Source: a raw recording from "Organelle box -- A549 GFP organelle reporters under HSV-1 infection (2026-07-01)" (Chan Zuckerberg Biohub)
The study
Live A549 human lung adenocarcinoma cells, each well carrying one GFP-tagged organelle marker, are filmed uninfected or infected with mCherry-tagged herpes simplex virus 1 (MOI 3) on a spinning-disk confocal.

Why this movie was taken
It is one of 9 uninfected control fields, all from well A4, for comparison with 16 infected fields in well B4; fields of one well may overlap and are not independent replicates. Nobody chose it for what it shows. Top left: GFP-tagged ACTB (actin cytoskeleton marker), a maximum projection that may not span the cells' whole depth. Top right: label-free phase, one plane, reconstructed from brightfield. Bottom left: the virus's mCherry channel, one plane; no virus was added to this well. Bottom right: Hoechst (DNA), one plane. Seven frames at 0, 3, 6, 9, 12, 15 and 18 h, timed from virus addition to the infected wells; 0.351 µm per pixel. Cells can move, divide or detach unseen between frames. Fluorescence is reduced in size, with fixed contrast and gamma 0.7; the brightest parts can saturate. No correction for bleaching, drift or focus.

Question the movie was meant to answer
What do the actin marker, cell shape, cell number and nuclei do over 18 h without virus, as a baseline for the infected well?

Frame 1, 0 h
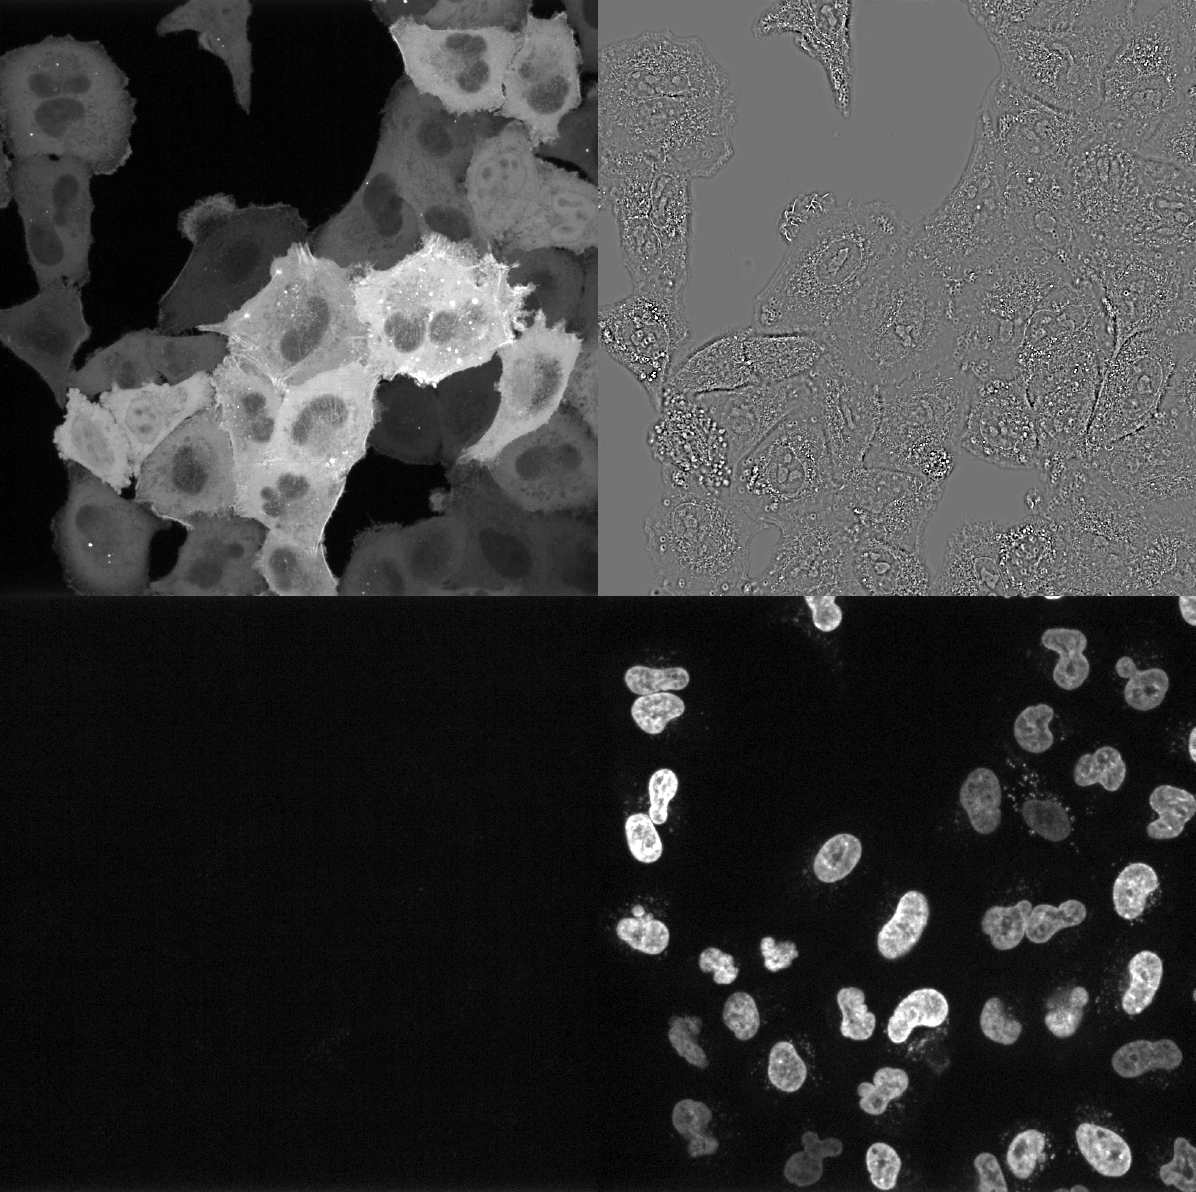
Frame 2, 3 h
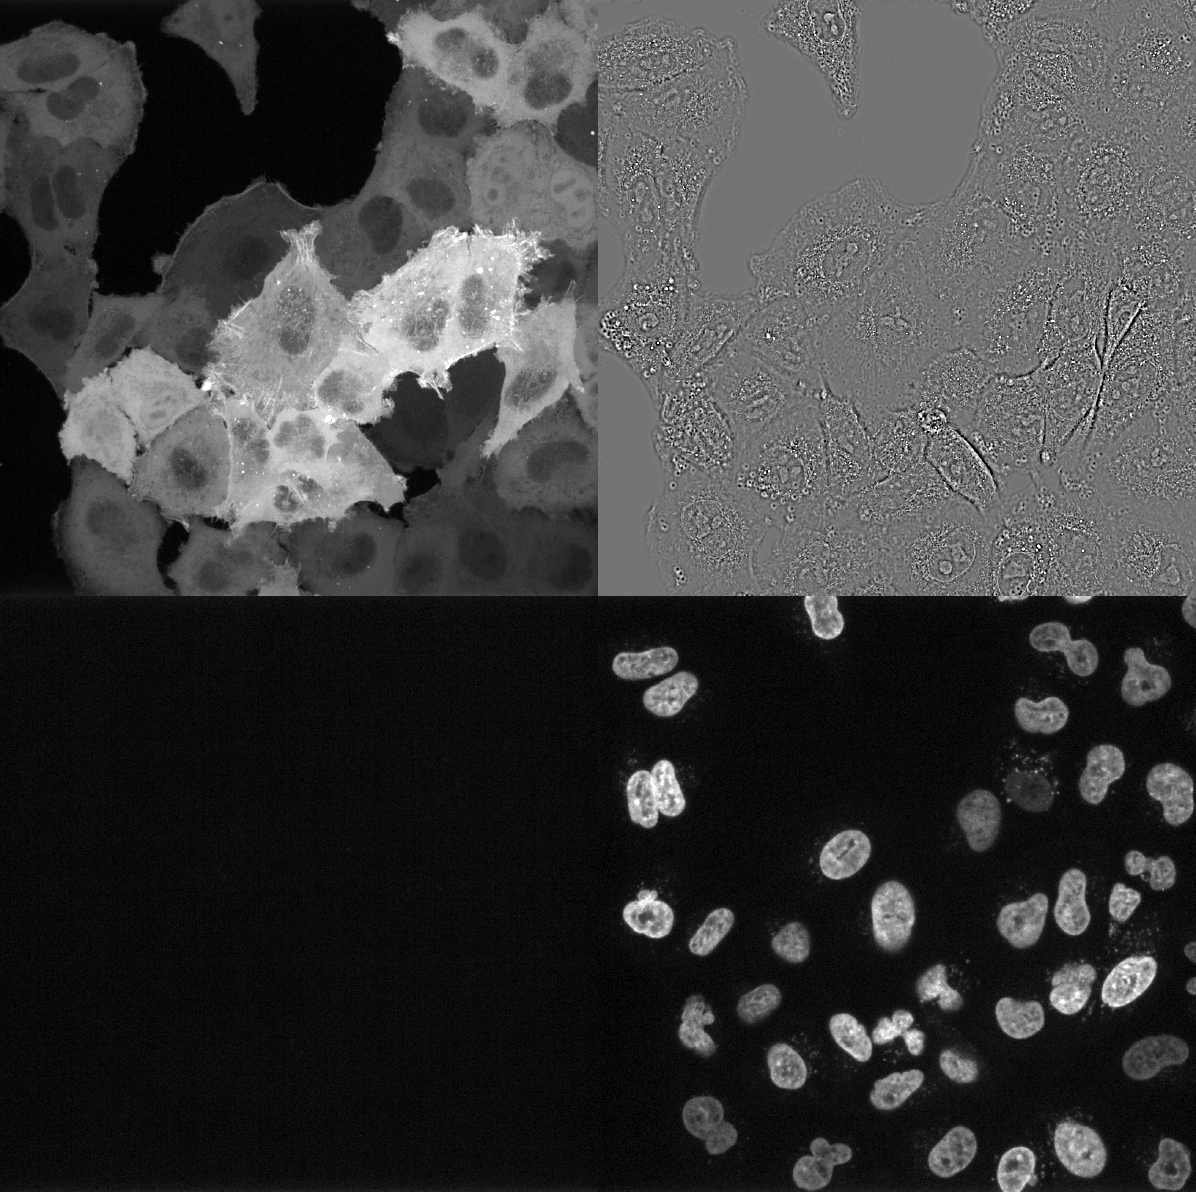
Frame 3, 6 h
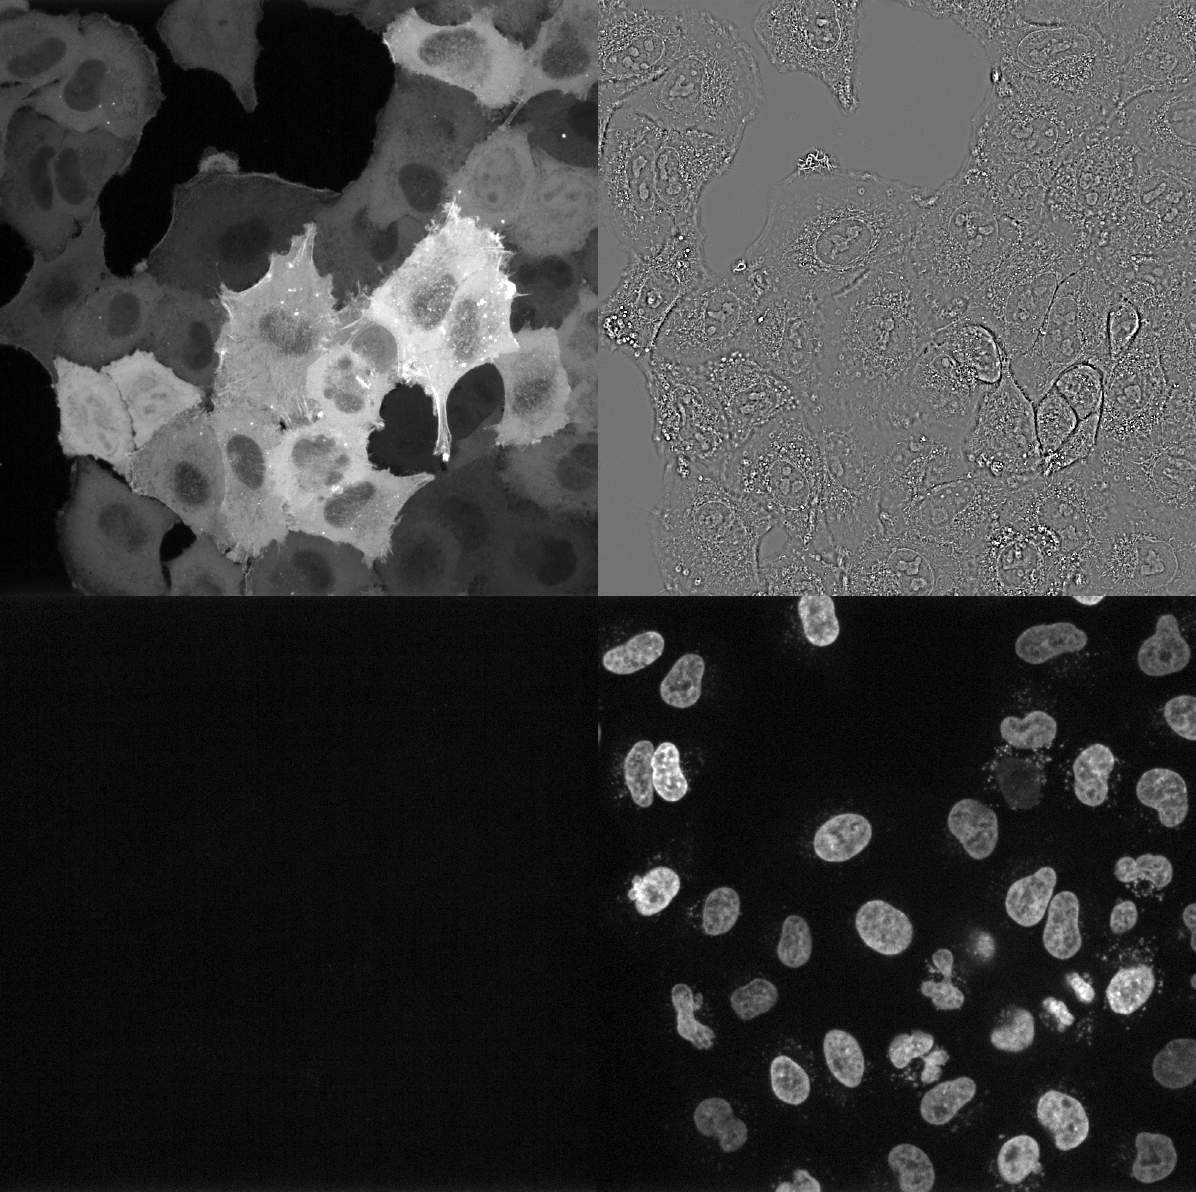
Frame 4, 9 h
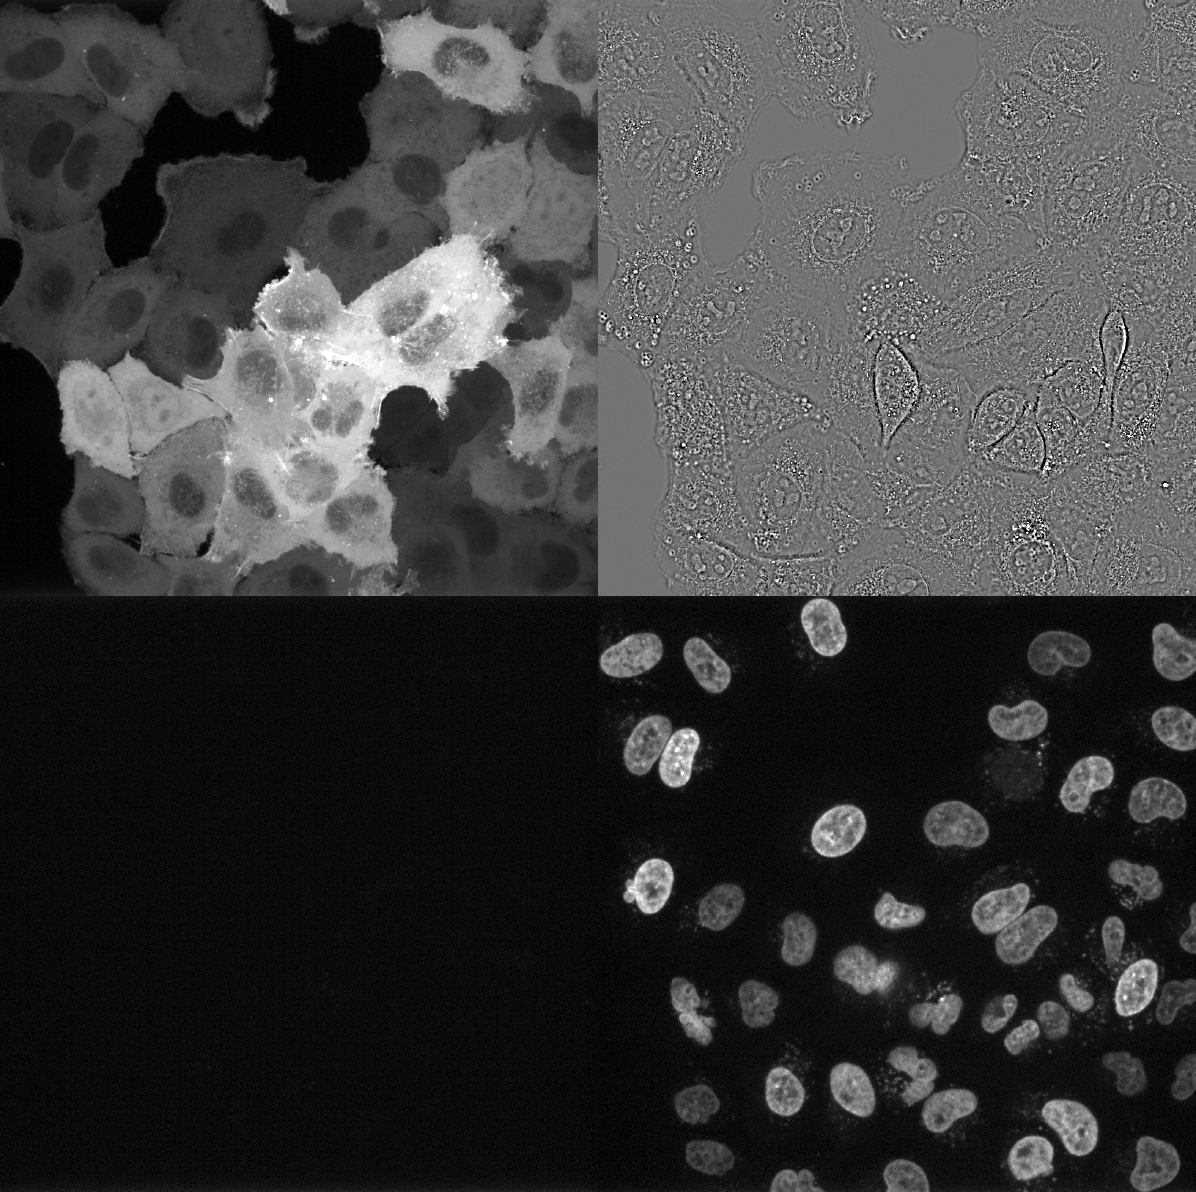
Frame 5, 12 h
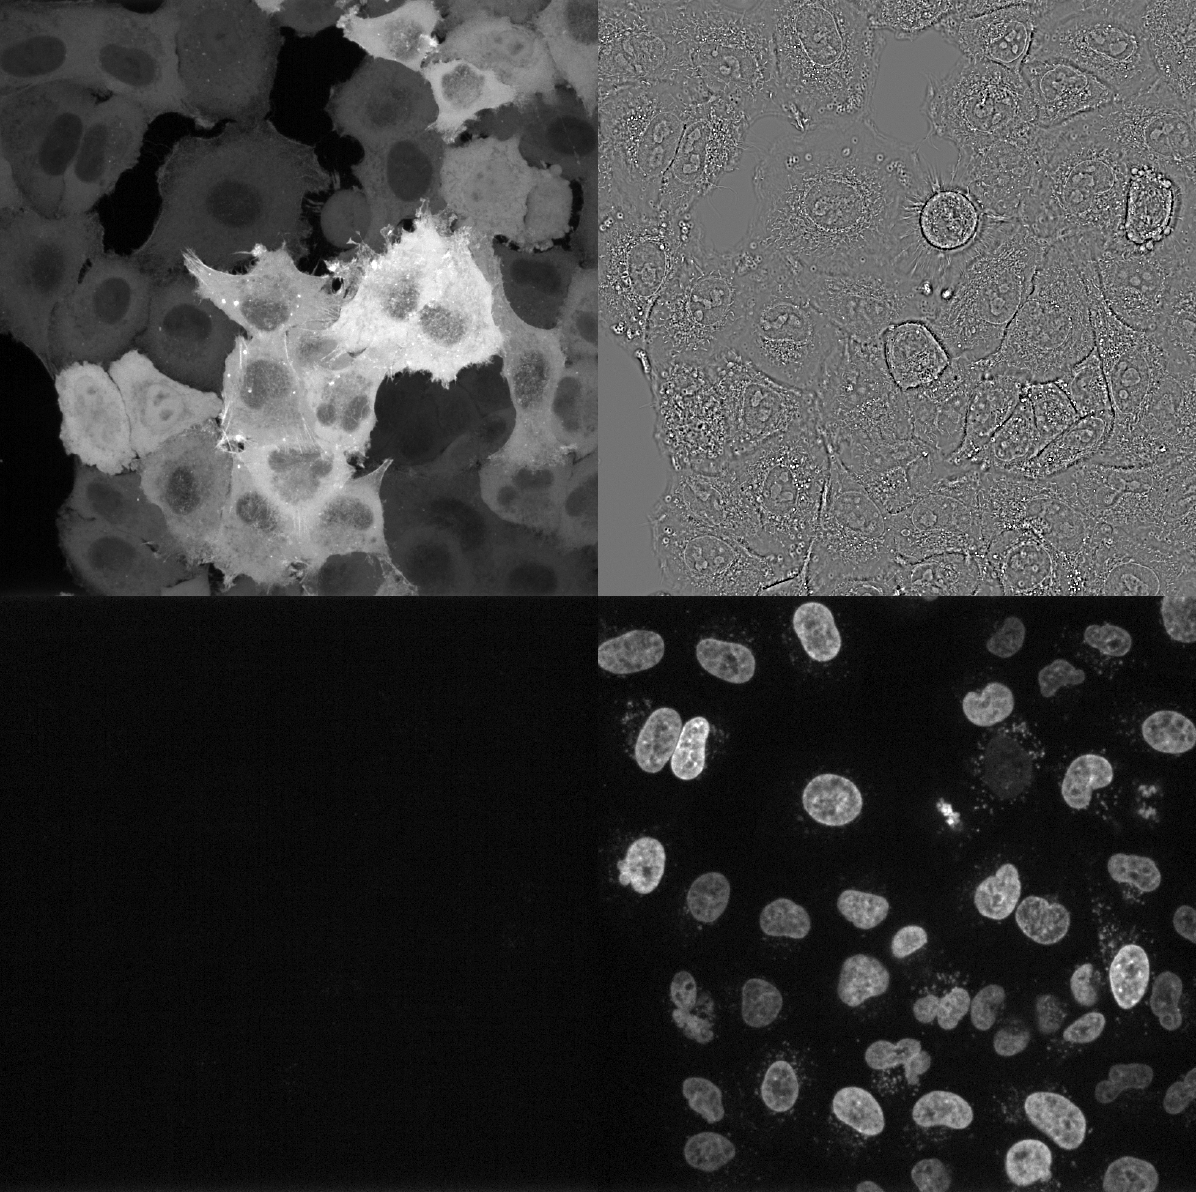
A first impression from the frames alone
A dumbbell nucleus smooths before division, and a probable daughter later forms a thin-necked dumbbell again. Seen: a strongly waisted nucleus at 0-3 h is a smooth oval at 6 h and kidney-shaped at 9 h. It is replaced by two smaller nuclei at 12 h, one of them lobed. At 15-18 h that lobed nucleus is a dumbbell with a thin neck, and the cell has not divided. The notes report these steps separately; linking them as one lineage is inferred from position and matching GFP level. If correct, the tendency to form a waist may pass through mitosis although the shape itself is erased. Possible causes are weak lamina, a chromatin bridge or dicentric chromosome, or a centrosome or microtubule arrangement that pinches the nucleus. A repeated local squeeze between crowded cells could give the same sequence.

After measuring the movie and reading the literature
Pinched nucleus rounds, divides; one daughter pinches again
In one uninfected lung cancer cell a dumbbell-shaped nucleus smoothed out, the cell apparently divided between frames, and one of the two daughters became dumbbell-shaped again; whether the tendency is passed on cannot be decided from the 21 divisions we could follow.

The inheritance claim comes first, because its decisive test cannot be run here: many lineages filmed densely in 3D with a lamin label and scored blind. What could be counted is ambiguous. Of 41 automated division candidates, 21 were accepted by eye. Clearly lobed daughters appear in 4 of 8 families with a lobed mother and 1 of 13 with an oval one (p=0.047), but in 3 of 7 against 1 of 13 without the cell that prompted the question (p=0.10). Scoring was not blind, and counting mild shapes removes significance (5 of 8 against 3 of 13, p=0.16). Solidity gives no significant mother/daughter correlation (0.18, p=0.42). So neither inheritance nor chance is established.

The sequence itself is real in this one lineage. A GFP-bright cell has a deeply waisted nucleus at 0-3 h (solidity 0.87, 0.85), a smooth elongated oval at 6 h (0.94) and a kidney at 9 h. At 12 h two nuclei of half the area replace it. Areas sum to 290 against 281 µm², Hoechst totals to 216 against 254, and GFP is 0.47-0.48 against 0.47, with no other cell in the window checked above 0.37. Mitosis was not filmed, so the link is inferred. One daughter becomes a dumbbell at 15-18 h with one sister's worth of DNA. The other gains only a shallow notch. The Hoechst image is a single plane, but the GFP projection independently shows both lobes.

Another field holds a similar case: a lobed nucleus smooths, divides, and both daughters are lobed (candidate 36). Against that, a snowman nucleus gives two near-oval daughters (candidate 37).

I favour independent, reversible interphase deformation (about 65%), since nuclei change shape without dividing: 17 losses and 12 gains of a lobed outline in 456 links. An inherited tendency stays possible (about 25%). Shared surroundings could mimic it. The mechanism is untested: stained cytoplasmic puncta sit nearer the notch than chance in 64 of 89 tracked nuclei, though only 14 of 25 in one field, and they may fill a notch rather than make it.

The record has no paper and does not mention nuclear shape. The nearest paper opened reports blebs forming within 12 h after mitosis in fibroblasts; the passages read do not compare mothers with daughters. What is new is small: one lineage and an undecided comparison. For the study, lobed nuclei occur in all four uninfected fields and belong to the baseline.

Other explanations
1. Inherited tendency to form a waist (lamina, ploidy, dicentric chromosome or clone trait): about 25%. For: 4 of 8 against 1 of 13 families by eye; candidate 36 repeats the sequence in another field. Against: solidity test not significant; candidate 37 (snowman for four frames) gives near-oval daughters; no significance without the index case at family level. Missing test: blind scoring of many dense 3D lineages with a lamin label; cannot be run here.
2. Shared local environment (crowding, same neighbours) affecting mother and daughters alike: contained within the first two readings and not separable here. For: nuclei as a whole smooth from 0 to 3 h (median solidity +0.006, 67 links, p=3e-6). Against as a full account: this parent smooths later, 3 to 6 h, and borders open space. No neighbour-contact measurement was made.
3. Chromatin bridge or faulty nuclear reassembly at this mitosis: about 7%. For: drawn-out corner at f5, waist afterwards. Against: no DNA strand to the sister visible at f5, and the mother was already waisted; single plane, mitosis unfilmed.
4. Wrong lineage or two overlapping nuclei: about 3%. Against: GFP, area and DNA bookkeeping.

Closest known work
Nearest: PMC13761373 (opened, selected passages). NLS-GFP time-lapse in mouse fibroblasts: blebs typically form within 12 h after mitosis and many long-lived ones need entry into mitosis to be reabsorbed. Same: a nuclear deformity appears in the hours after division. Differs: blebs, not a mid-nuclear waist; here the waist is lost before division. The passages read do not test mother/daughter resemblance.
PMC13327547 (opened, selected passages): progerin-expressing cells become lobed after division. Same: lobing follows mitosis. Differs: induced by mutant lamin A.
PMC4350100 (opened, selected passages): YB-1 knockdown HeLa cells assemble lobed G1 nuclei through misplaced microtubules. Differs: knockdown.
PMC8534263 (opened, selected passages): lobed nuclei in ZO-2-depleted MDCK cells, linked to microtubule instability. Mechanistic lead.
PMC2222239 (opened, selected passages): yeast envelope deformities are not inherited by daughter nuclei. Same question; closed mitosis.
PMC10322708 (abstract only): heritable transcriptional defects from micronuclei and bridges.
Left as new: only the description of this lineage and the small, undecided mother/daughter comparison.

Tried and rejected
My first mother/daughter test (1 of 4 against 4 of 38 daughters, p=0.41) is withdrawn: a solidity cut of 0.9 missed lobed mothers (candidates 36 and 37) and both daughters of candidate 26 fell on one track. I had also read candidate 36 as an oval-mother counterexample; its mother is lobed at f1-f2, so it supports recurrence. The retracked test still has faults: candidates 9 and 10 share a daughter track, mothers 9, 10, 11, 17 and 26 are seen in one frame only, and candidate 18's mother may be overlapping nuclei. The daughters of candidate 6 were scored partly from a check because automated linking lost them at f7.
The detector's 69 of 846 waisted nuclei includes many touching neighbours, so it is not used as a prevalence. The a check gain/loss counts have the same fault and are replaced by a check. The puncta test in a check treated 175 nucleus-frames as independent; replaced by 89 tracks in a check. Within the index lineage puncta point to the largest notch in five of seven frames and not at f5 or f7.
Neighbour as parent and two overlapping nuclei: rejected.

